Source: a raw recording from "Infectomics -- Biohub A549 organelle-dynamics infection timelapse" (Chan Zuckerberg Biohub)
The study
Live A549 human lung adenocarcinoma cells carrying a fluorescent organelle reporter and a viral-infection sensor were filmed in 3D on the Mantis label-free and light-sheet microscope, uninfected or infected with Zika or dengue virus. The collection follows organelles over time during infection.

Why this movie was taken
It is one of 12 uninfected control fields (no virus or vehicle added), from well B4, for comparison with dengue-infected fields (MOI 5). Nobody chose it for what it shows. Top: green = SEC61B (endoplasmic reticulum), magenta = mCherry viral sensor. From general knowledge, not the record, such sensors are anchored in the endoplasmic reticulum and move into the nucleus when cut by the viral protease. Bottom: label-free phase of the same field, one plane. 50 frames, 26.6 min apart, 3.5 to 25.24 h after other wells were infected (taking the archive's time as the first frame); 0.182 µm per pixel. Fluorescence is a projection that may not span the cells' depth, reduced in size, fixed contrast, gamma 0.7; bright parts can saturate. Bleaching, drift and focus are uncorrected. Fields of one well may overlap.

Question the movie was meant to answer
Without virus, how do the cells, their endoplasmic reticulum marker and the sensor signal look and behave over about 22 h?

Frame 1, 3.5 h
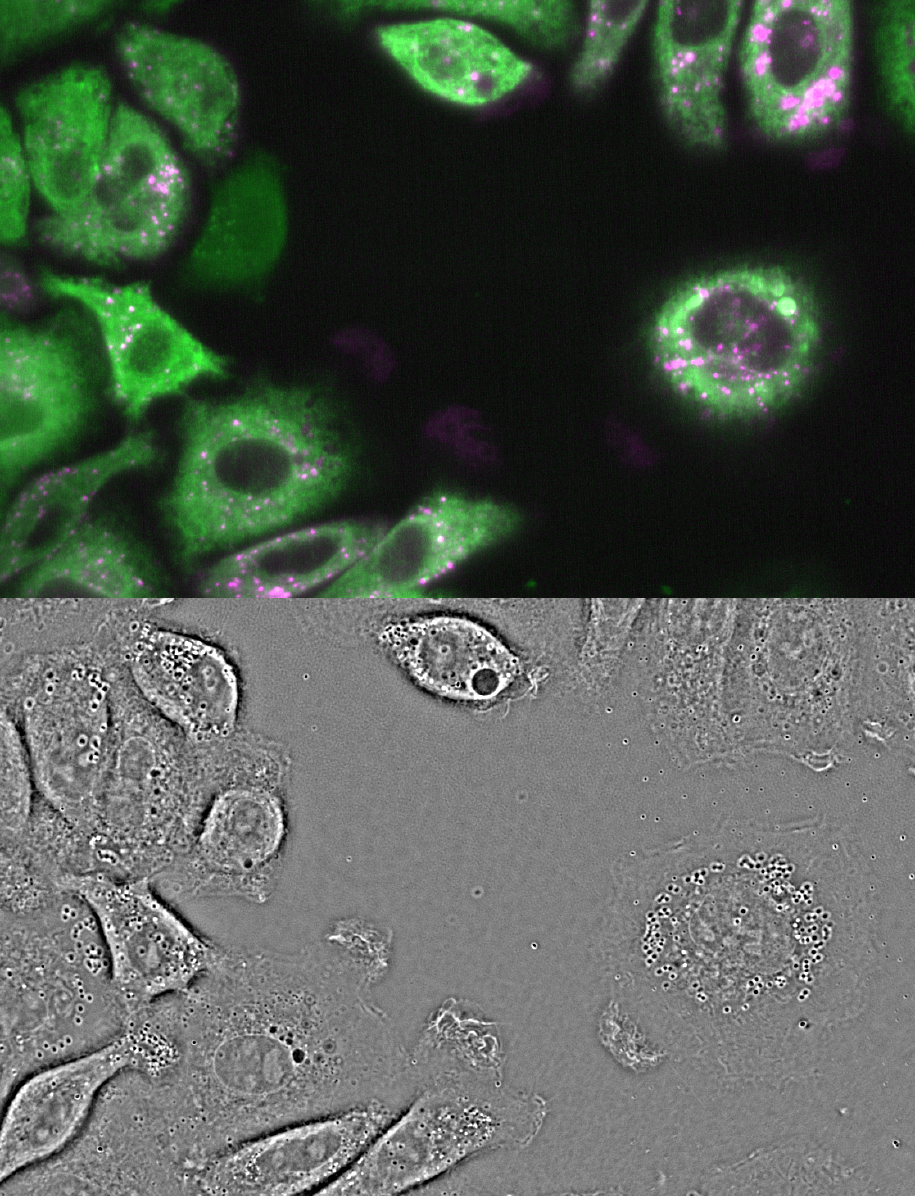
These are A549 cells, a lung adenocarcinoma line that grows as flat, motile, dividing epithelial cells. SEC61B is a subunit of the ER translocon, the channel that feeds new proteins into the ER, so its tag maps the ER network. The mCherry sensor is probably ER-anchored too, and would enter the nucleus only if a viral protease cut it, as in a published flavivirus reporter of this type, which stayed out of nuclei in mock-infected cells [PMC9640912]. With no virus here, the field tests what the ER, the sensor and cell behaviour do on their own over about 22 h.

At the start most cells are spread and attached, in loose groups around open substrate they could migrate or divide into. SEC61B fills the cytoplasm around darker nuclei, densest near the nucleus and thinning toward the edge. The sensor shows no clear nuclear filling, as expected without protease. Much of its visible signal sits in cytoplasmic puncta, which may be lysosomes, since mCherry can be clipped from its partner there and keep fluorescing [PMC3931630]; puncta over the large isolated cell's nucleus could lie above or below it in the projection. That cell carries a ring of refractile granules, lipid droplets or vesicles, around its nucleus, a few bright SEC61B bodies and patches, and a broad thin lamella that phase shows beyond its ER-rich centre. Expression varies between cells, so each is best compared with itself. Faint sensor-channel patches lacking SEC61B coincide with folded, refractile ridges over open substrate, probably membrane ruffles on lamellae too thin to show otherwise.

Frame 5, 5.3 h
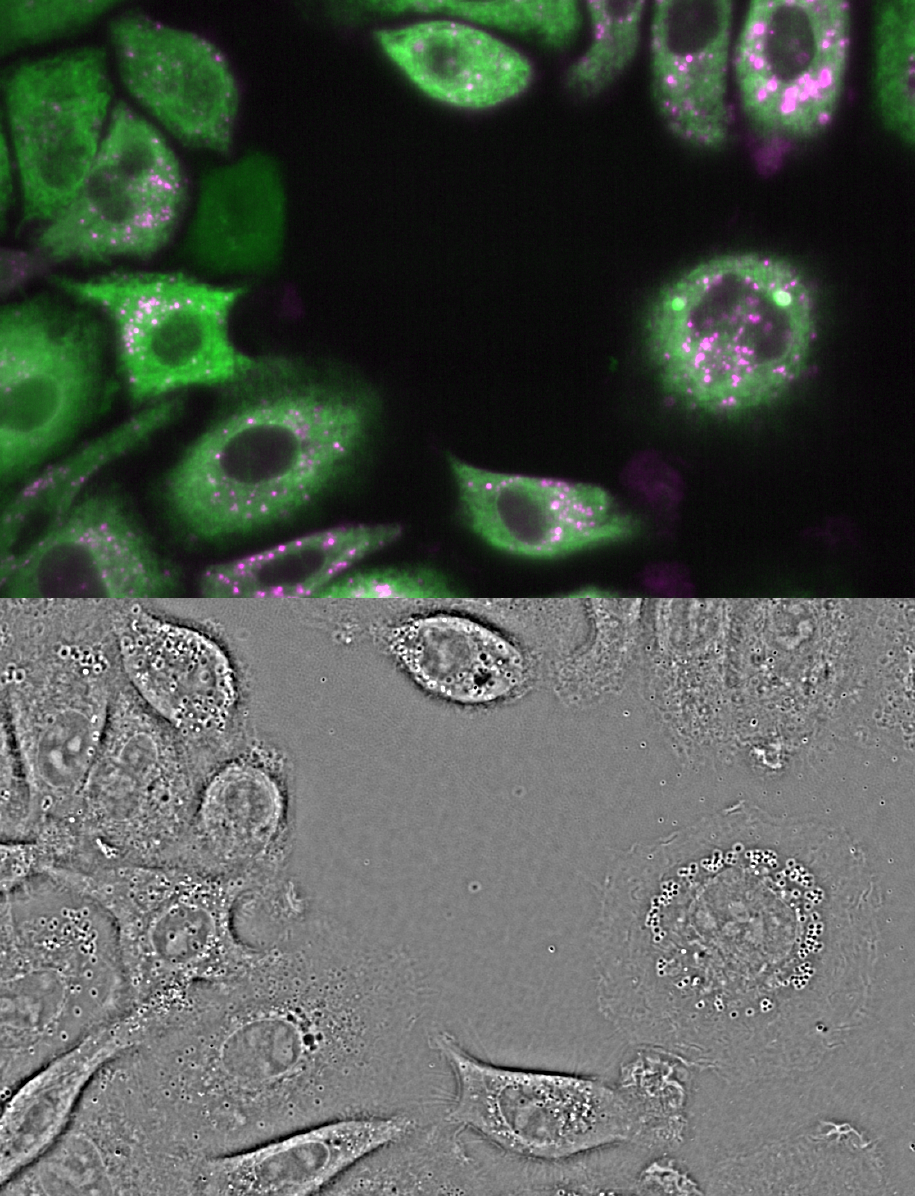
One cell leaves its group and crawls into the open substrate. It breaks contact with the spindle-shaped neighbour by about 4.4 h, and by 5.3 h its nucleus has moved about 21 µm, somewhat more than half a cell length, leaving thin retraction fibres and later a pointed tail. Its sensor puncta gather ahead of the nucleus, as lysosomes often do in polarised migrating cells. Actin-driven protrusion at the ruffled front and rear contraction probably power this.

In a second spindle-shaped cell, alone beneath the group across the gap, a large vacuole excludes SEC61B but not the sensor. It becomes granular, then shrinks to a small dark body by 5.3 h as its SEC61B gap closes, suggesting an endocytic compartment digesting or condensing its contents, although focus may contribute. The large isolated cell stays put; its granules form a tidier ring, its sensor puncta regroup over and beside the nucleus, and its SEC61B patches reduce to two bright bodies by 4.4 h.

Ruffles come and go at the margins of several cells, again with faint sensor signal and no SEC61B. No nucleus fills with sensor; a weak haze over the migrating cell's nucleus, about 60% of its cytoplasmic level, is the baseline here.

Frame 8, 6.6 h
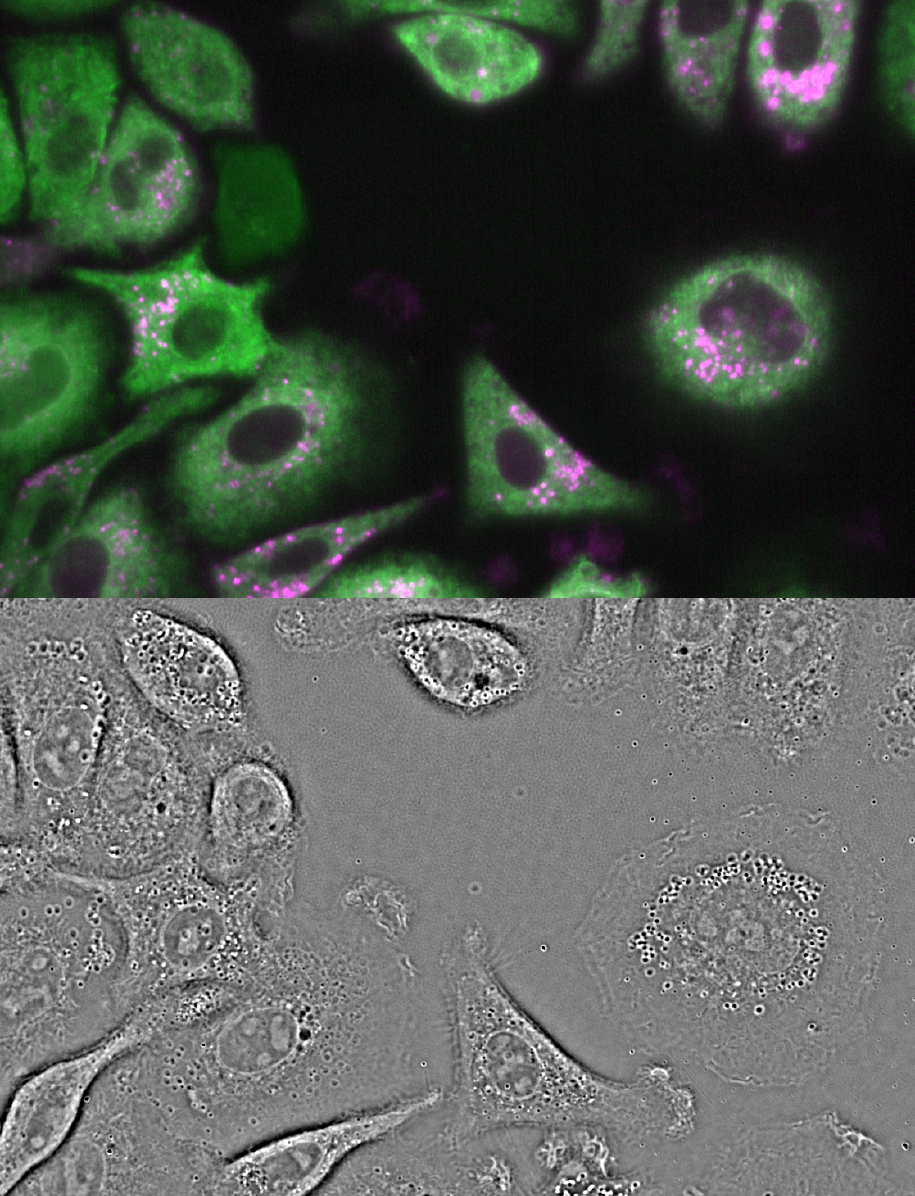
The migrating cell stops travelling in one direction and repolarises. Its former tail corner grows a ruffled protrusion by 5.7 h, which broadens into a second arm at 6.2 h, then narrows as ruffling returns at the opposite tip by 6.6 h. Competing actin-driven fronts probably pull the cell into its triangular shape; its sensor puncta stay on the original front side of the nucleus.

Many ruffles rise at cell edges with a faint sensor signal and little SEC61B. Folded plasma membrane carrying a little sensor could explain this; autofluorescence is less likely, because sensor-free cells in another well show no comparable signal. The spindle cell below also lengthens its tip.

In the large isolated cell, the SEC61B bodies disappear one after the other, so they may disperse, be degraded or leave the imaged depth. Its nucleus is a notched crescent, unlike the smooth oval of the migrating cell, and the sensor puncta gather into its hollow. Organelles clustered at the centrosome could be pressing into it, as proposed for lobed nuclei of granulocytic cells [PMC516025]. Its nuclear area, like the migrating cell's, shows weak sensor haze: without virus, this is baseline or overlying signal.

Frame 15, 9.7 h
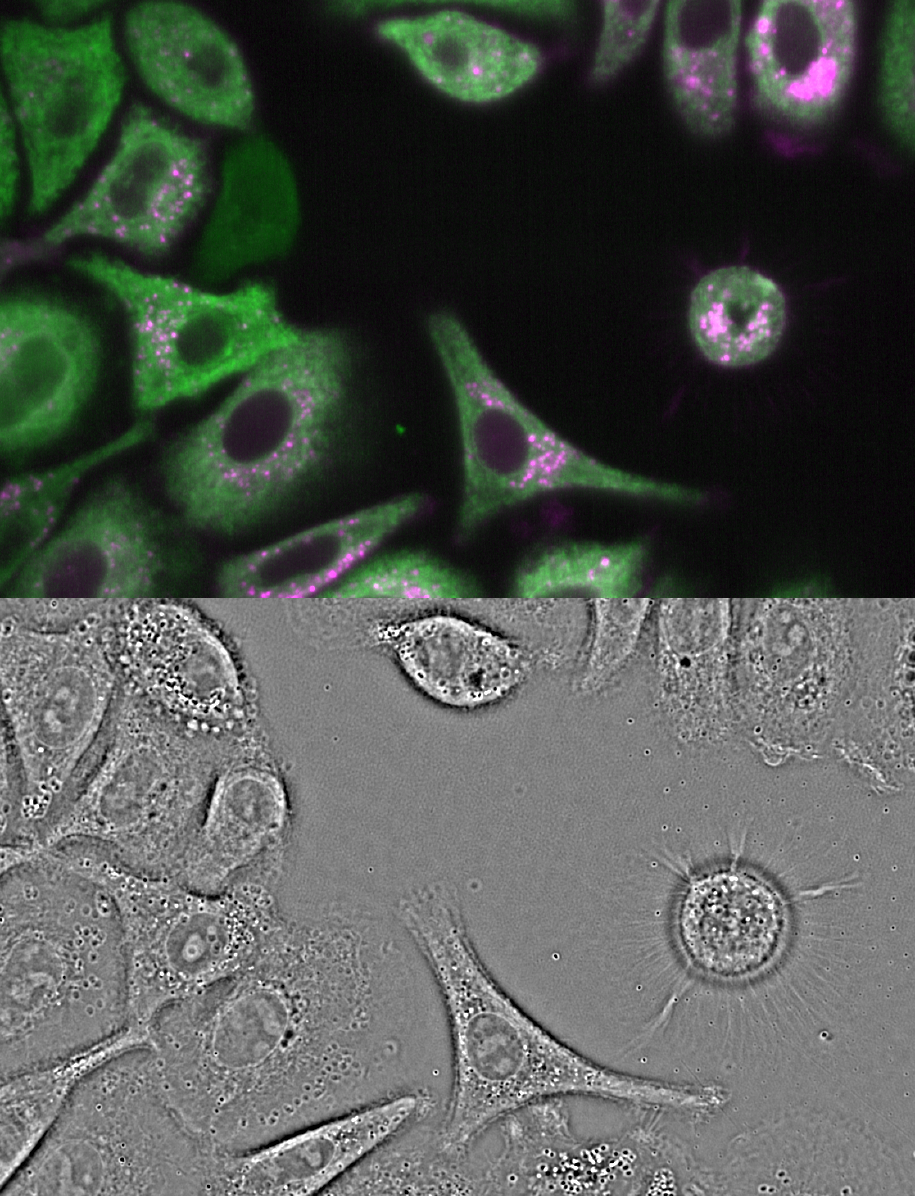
The large isolated cell rounds up, most likely to enter mitosis. Its broad lamella draws in gradually to 8.8 h, radial retraction fibres appear by 9.3 h, and within the next 27 minutes the cell body becomes a compact sphere about 17 µm across, still tethered to the substrate. In other mitotic cells, adhesion disassembly, cortical myosin tension and osmotic pressure drive such rounding. Its crescent nucleus, with sensor puncta packed in the hollow, shows as two dark lobes at 8.8 h that fade by 9.3 h, so the nucleus was lobed before any division. SEC61B and sensor puncta then surround one small dark centre, which could be the chromosome and spindle region excluding membranes; no chromosome marker confirms this. Detachment or early death could also round a cell, but it shows no obvious blebbing or fragmentation, and division would settle it.

Its retraction fibres carry faint sensor-channel signal without visible SEC61B, which favours the plasma-membrane explanation for the ruffles.

The former migrating cell stretches between opposing tips that ruffle at different times, while its nucleus moves little, consistent with a tug-of-war between fronts. Its puncta keep their side of the nucleus.

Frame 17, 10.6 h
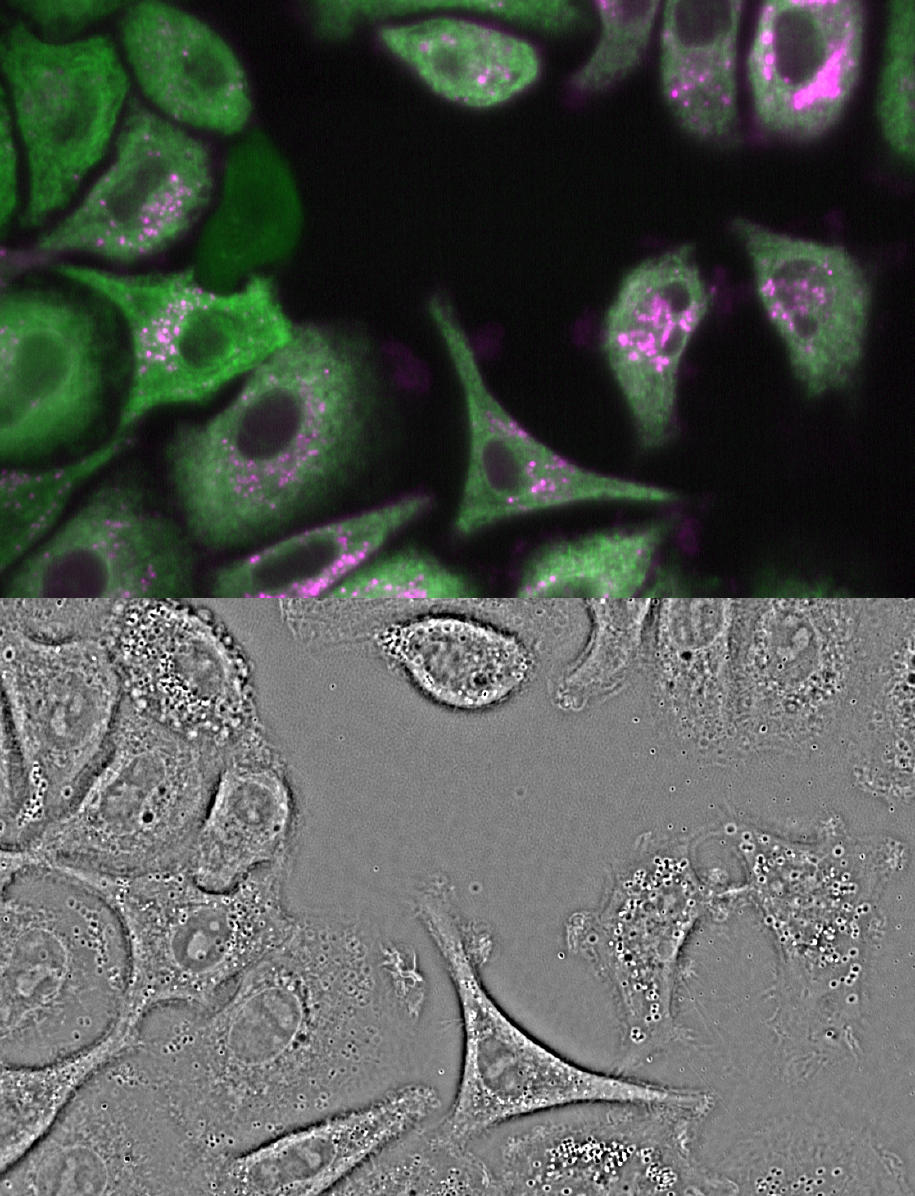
The rounded cell divides, confirming mitosis over detachment or death. Anaphase, furrowing and early respreading all fall between 9.7 and 10.2 h, when two flattened daughters appear, joined by a thin bridge. Actomyosin contraction probably pinched the cell, and renewed adhesion and actin protrusion now spread the daughters. At 10.6 h they are longer and flatter, with ruffles mostly at their outer margins. The bridge remains visible in phase, so abscission is probably incomplete, as is common for hours after furrowing.

Both daughters inherit SEC61B-marked ER, sensor puncta and refractile granules, though one appears to receive more punctate sensor signal. Their puncta cluster around and over small, irregular dark areas that could be reforming nuclei or vacuoles. Neither shows uniform nuclear sensor filling, so division without virus does not mimic the expected cleaved-sensor pattern here.

The flat cell near the triangular cell raises a ruffle at its margin at 10.6 h, again with faint sensor-channel signal and little SEC61B.

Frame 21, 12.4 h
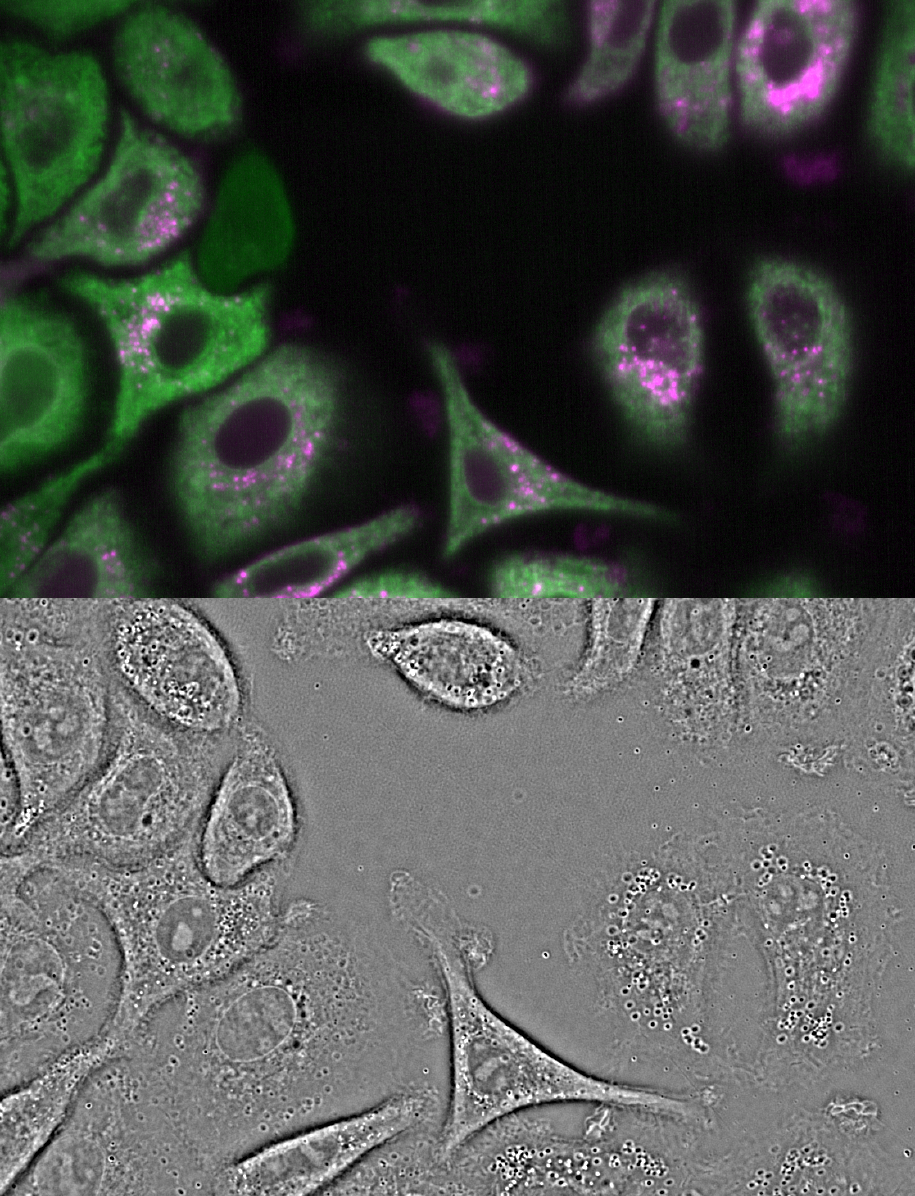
The two daughters rebuild their interphase layout. The irregular dark areas seen at 10.6 h resolve by 11.0 h into larger nuclei outlined by a SEC61B rim, as expected where ER is continuous with the reformed nuclear envelope, and phase shows nucleoli by 11.9 h. The right daughter's nucleus smooths into an oval by 12.4 h, but the left one stays lobed. Their mother's nucleus was a crescent, so an uneven nuclear shape can come back after mitosis. This favours reforming, lobed nuclei, although some of the earlier dark areas may have been vacuoles. Nuclear import and chromatin decondensation probably drive the enlargement.

Sensor puncta gather mainly beside each nucleus, possibly around the reassembling microtubule centre, and the daughter that inherited more stays brighter. Both nuclei keep a weak sensor haze, but no strong filling appears.

The daughters flatten and extend broad lamellae, with granules back around their nuclei. The bridge, still clear at 11.0 h, is hard to trace by 12.4 h, so abscission or covering by the lamellae are both possible.

The triangular cell remains in its tug-of-war, ruffling along the arm nearer the flat cell at 12.4 h as the opposite one narrows.

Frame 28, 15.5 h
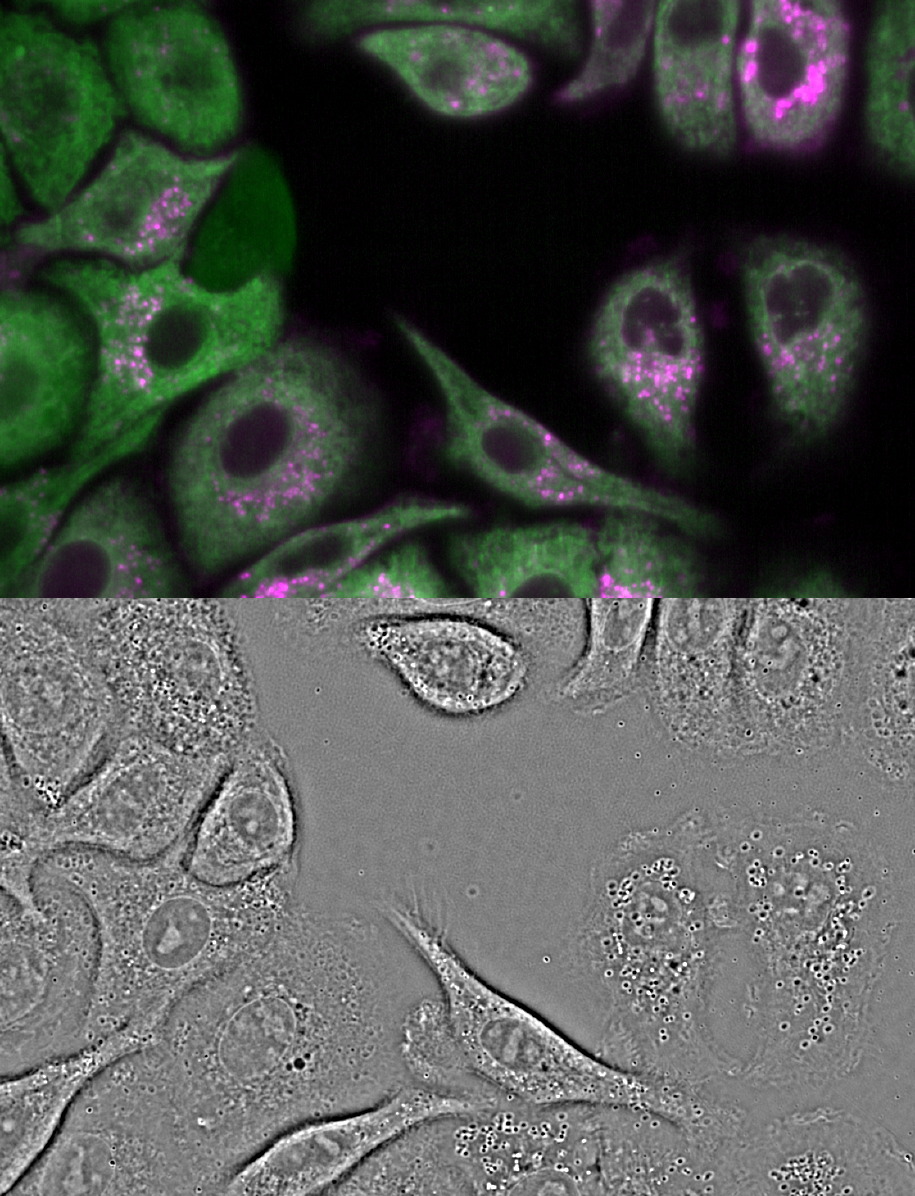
The triangular cell resolves its three-way tug-of-war by giving up a front. Its lower corner narrows through 13.3 h and has been pulled in by 14.1 h, leaving a spindle between two opposed ends; loss of adhesion there and rear contraction probably let tension line up along one axis. The arrangement lasts little more than an hour. The upper end broadens, then by 15.5 h collapses to a point trailing retraction fibres, while a ruffled lamella opens on the flank facing the flat cell and the other end fans out. Sensor puncta stay on the same side of the nucleus throughout.

The daughters spread until their lamellae meet around an open gap. The left nucleus stays lobed, and the right one, smooth at 12.8 h, becomes lobed by 14.6 h with SEC61B strands across it. Envelope folds, granule indentation or overlying ER could explain this; since it develops hours after division, uneven chromosome segregation alone is a poor fit for the right nucleus.

Sensor puncta rearrange in the cell with the brightest sensor, but no nucleus fills strongly.

